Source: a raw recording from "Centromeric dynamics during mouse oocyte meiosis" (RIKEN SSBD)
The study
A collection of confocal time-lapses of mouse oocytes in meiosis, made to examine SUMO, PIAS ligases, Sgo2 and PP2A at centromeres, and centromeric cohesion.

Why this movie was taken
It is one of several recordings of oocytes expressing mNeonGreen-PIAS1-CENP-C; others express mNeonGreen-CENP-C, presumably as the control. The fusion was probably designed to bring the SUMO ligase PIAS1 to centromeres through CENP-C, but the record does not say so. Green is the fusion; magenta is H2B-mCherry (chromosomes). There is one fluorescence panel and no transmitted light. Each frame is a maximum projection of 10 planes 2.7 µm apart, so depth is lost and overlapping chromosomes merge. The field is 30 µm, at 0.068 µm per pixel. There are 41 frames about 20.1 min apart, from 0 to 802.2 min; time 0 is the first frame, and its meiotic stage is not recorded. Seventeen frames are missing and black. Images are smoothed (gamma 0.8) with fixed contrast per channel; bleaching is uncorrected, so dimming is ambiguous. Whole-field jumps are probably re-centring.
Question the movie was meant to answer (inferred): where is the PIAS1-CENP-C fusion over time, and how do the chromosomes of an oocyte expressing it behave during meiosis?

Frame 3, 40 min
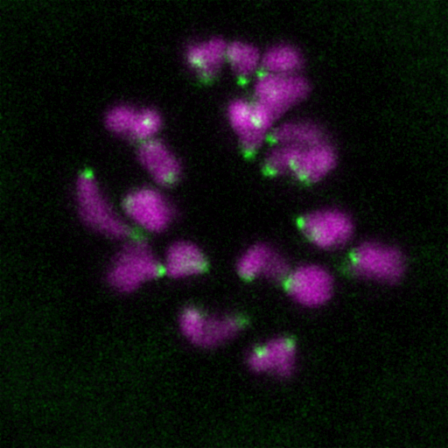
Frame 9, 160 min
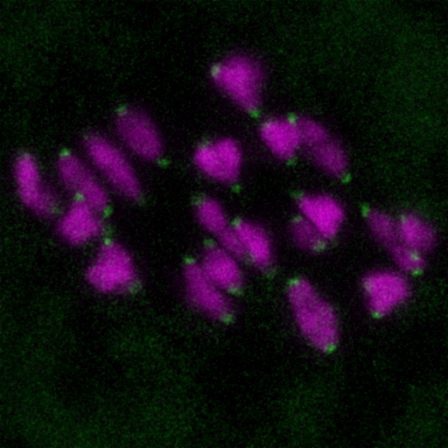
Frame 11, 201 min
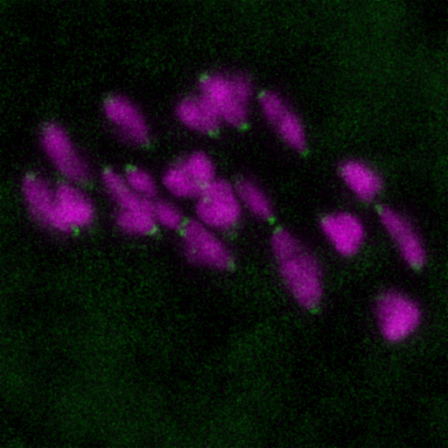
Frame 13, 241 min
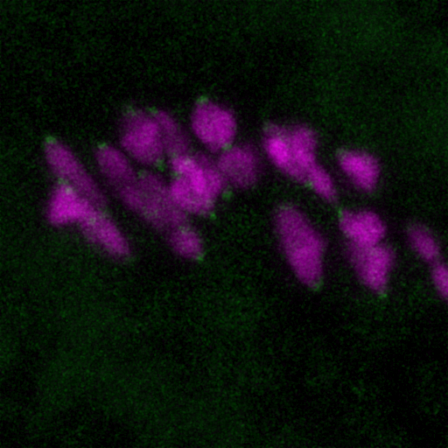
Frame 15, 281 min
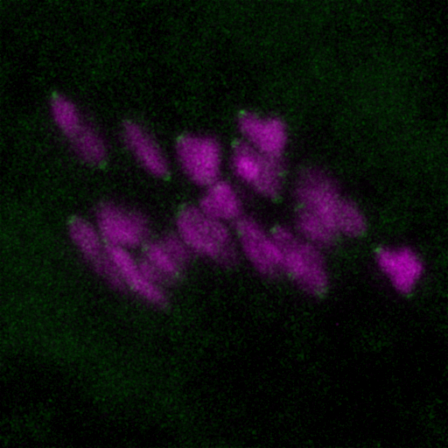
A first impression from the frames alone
The fusion fades from centromeres before the first division, unevenly between bivalents. Seen: foci are strong at 20-40 min, faint by 160-241 min and barely detectable at 341 min. In the same frame some bivalents keep a focus at both ends while others show one or none. The diffuse haze becomes more evident. The earlier comparison in the notes says same-day CENP-C foci stayed strong, which makes general bleaching an unlikely main cause. Inference: recruiting PIAS1 may destabilise the fusion's own retention, for example through SUMO-directed removal or modification of CENP-C or its neighbours. Poor incorporation or competition from endogenous CENP-C is also possible. Unequal foci may simply reflect depth.

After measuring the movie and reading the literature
Tethered SUMO ligase fades from centromeres before division
In all three mouse eggs examined that make the centromere protein CENP-C joined to the SUMO ligase PIAS1, the fusion dimmed at centromeres before the first division, strongly in one and moderately in two, and faster than CENP-C alone did in three control eggs; why it dims is untested.

The tests that would establish a cause (ligase-dead fusion, SUMO inhibition, endogenous CENP-C stain, FRAP, expression level) cannot be run on these movies. What follows is about the fading only.

CENP-C anchors the kinetochore to centromeric chromatin. These oocytes carry it fused to the SUMO ligase PIAS1, apparently to hold SUMO activity at centromeres. In this oocyte the fusion does not stay at full strength until homologues separate. The 30 strongest foci fall from 100 at 40 min to 25 at 241 min and 12-17 at 342-362 min, against a detector floor of 6-9. Weak foci survive past anaphase.

Aligned to the first separate bivalents and cut before anaphase, loss is 0.37, 0.14 and 0.08 per hour in three fusion oocytes and 0.04-0.05 in three oocytes with CENP-C alone. The order holds for any number of foci from 10 to 40 and for a wide aperture. With three against three, p can be no lower than 1/20. Against the claim, the slowest fusion oocyte overlaps the controls in its interval, and its unaligned focus-to-chromosome ratio was like theirs. The steep early fall belongs to one oocyte of three.

The maximum projection could not easily make this fall, because a wider aperture and a nearly steady chromosome label give the same answer. Bleaching is bounded by same-day controls only if exposure was equal. Projection and 2.7 µm planes could, however, make foci look unequal. Variation among foci exceeds that of dimmed controls, but it was as high before fading and did not clearly rise in the sibling oocytes. Missing foci are about as many as dimming alone predicts. The rising haze is found in same-day controls and not in the siblings, so it does not show where the fusion went.

SUMO-driven eviction is possible: losing the protease SENP6 hyper-SUMOylates CENP-C and removes it from human centromeres (related), and p97 extraction has been proposed. That is the nearest known result; new here is only a time course in three oocytes. A bulky fusion that binds poorly would also be lost: chicken CENP-C mutants that do not bind CENP-A properly become mobile in mitosis. The wide spread of rates fits differences in binding, competition or supply at least as well.

The probable source, Ding et al. 2018, was not available, so it may already mention this. The practical point is narrow: in these three oocytes the tethered fusion is already reduced before anaphase I, so its amount in the later period, when SUMO is reported to maintain cohesion, should be measured and not assumed.

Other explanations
(1) SUMO-driven removal (the reader's inference), about 20%. For: loss of SENP6 hyper-SUMOylates CENP-C and displaces it from centromeres without lowering its cellular level; a review proposes p97-dependent extraction. Against: no SUMO measurement or ligase-dead control; no dose relation shown; the 3 oocytes still divide. (2) Falling supply of fusion (mRNA decay or degradation, with turnover), about 20%. For: haze falls slightly in both siblings and oocytes differ. Against: haze does not fall in the main, fastest-fading movie. (3) Bleaching as main cause, about 10%: uncorrected, and equal exposure on a given day is assumed. Against: same-day controls at the same interval retain 0.78-0.86. It probably contributes some of the slow loss common to all. (4) Depth, focus, projection or display, under 5% for the fading: the wide aperture gives similar or greater loss and H2B changes only to 0.86 in the main movie and rises in siblings. About 65% for much of the unevenness. (5) Stage difference: stage alignment did not remove the difference, but time zero was set by eye, and controls L1 and L14 stay in metaphase-like plates to the end, so no post-anaphase comparison is valid.

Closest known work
Nearest: PMC6981222 (opened). Same: CENP-C leaves centromeres when centromeric SUMOylation is altered. Differs: human cells, loss of the protease SENP6 and not a tethered ligase, and SUMO was measured. Left as new: the time course of a PIAS1-CENP-C fusion in 3 mouse oocytes, without a cause. PMC6726658 (opened): SENP6 knockdown depletes CENP-C and other CCAN proteins from chromatin; same differences. PMC10172491 (opened): review of SUMO and p97 in centromere removal; also says PIAS4 loss lowers CENP-A, which argues that SUMO ligase activity is not simply destructive. PMC8942963 (opened): chicken CENP-C is less mobile in mitosis, and mutants that do not bind CENP-A properly are more mobile; supports the weak-binding alternative; no PIAS1, no oocytes. PMC13679647 (opened): mNeonGreen-CENP-C localises to mouse oocyte kinetochores, like the controls; no PIAS1 fusion in passages read. PMC12436617 (opened): cites Ding 2018 for SUMO and PIAS in cohesion after anaphase I. PMC6892545 (not opened, abstract only): Ulp2 prevents kinetochore hyper-sumoylation in yeast.

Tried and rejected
Bleaching as main cause: disfavoured by same-day controls, exposure not recorded. Defocus and projection: wide aperture gave similar or greater loss. Gamma and clipping: gamma undone, clipping biases against the finding. Number of foci chosen: top 10 to 40 give the same order. Crowded early frames: removed, main rate unchanged at -0.34/h. Stage mismatch: aligned, order unchanged. Focus-to-H2B slopes of a check: discarded because small values were clamped; the unclamped endpoint ratios are reported, including the one against the claim. Counts as evidence of bivalents lacking fusion: rejected, dimmed controls lose similar numbers. Haze as released fusion: rejected, it follows recording day. Tracking single centromeres: not attempted (20 min gaps, missing frames). Post-anaphase comparison: not made.

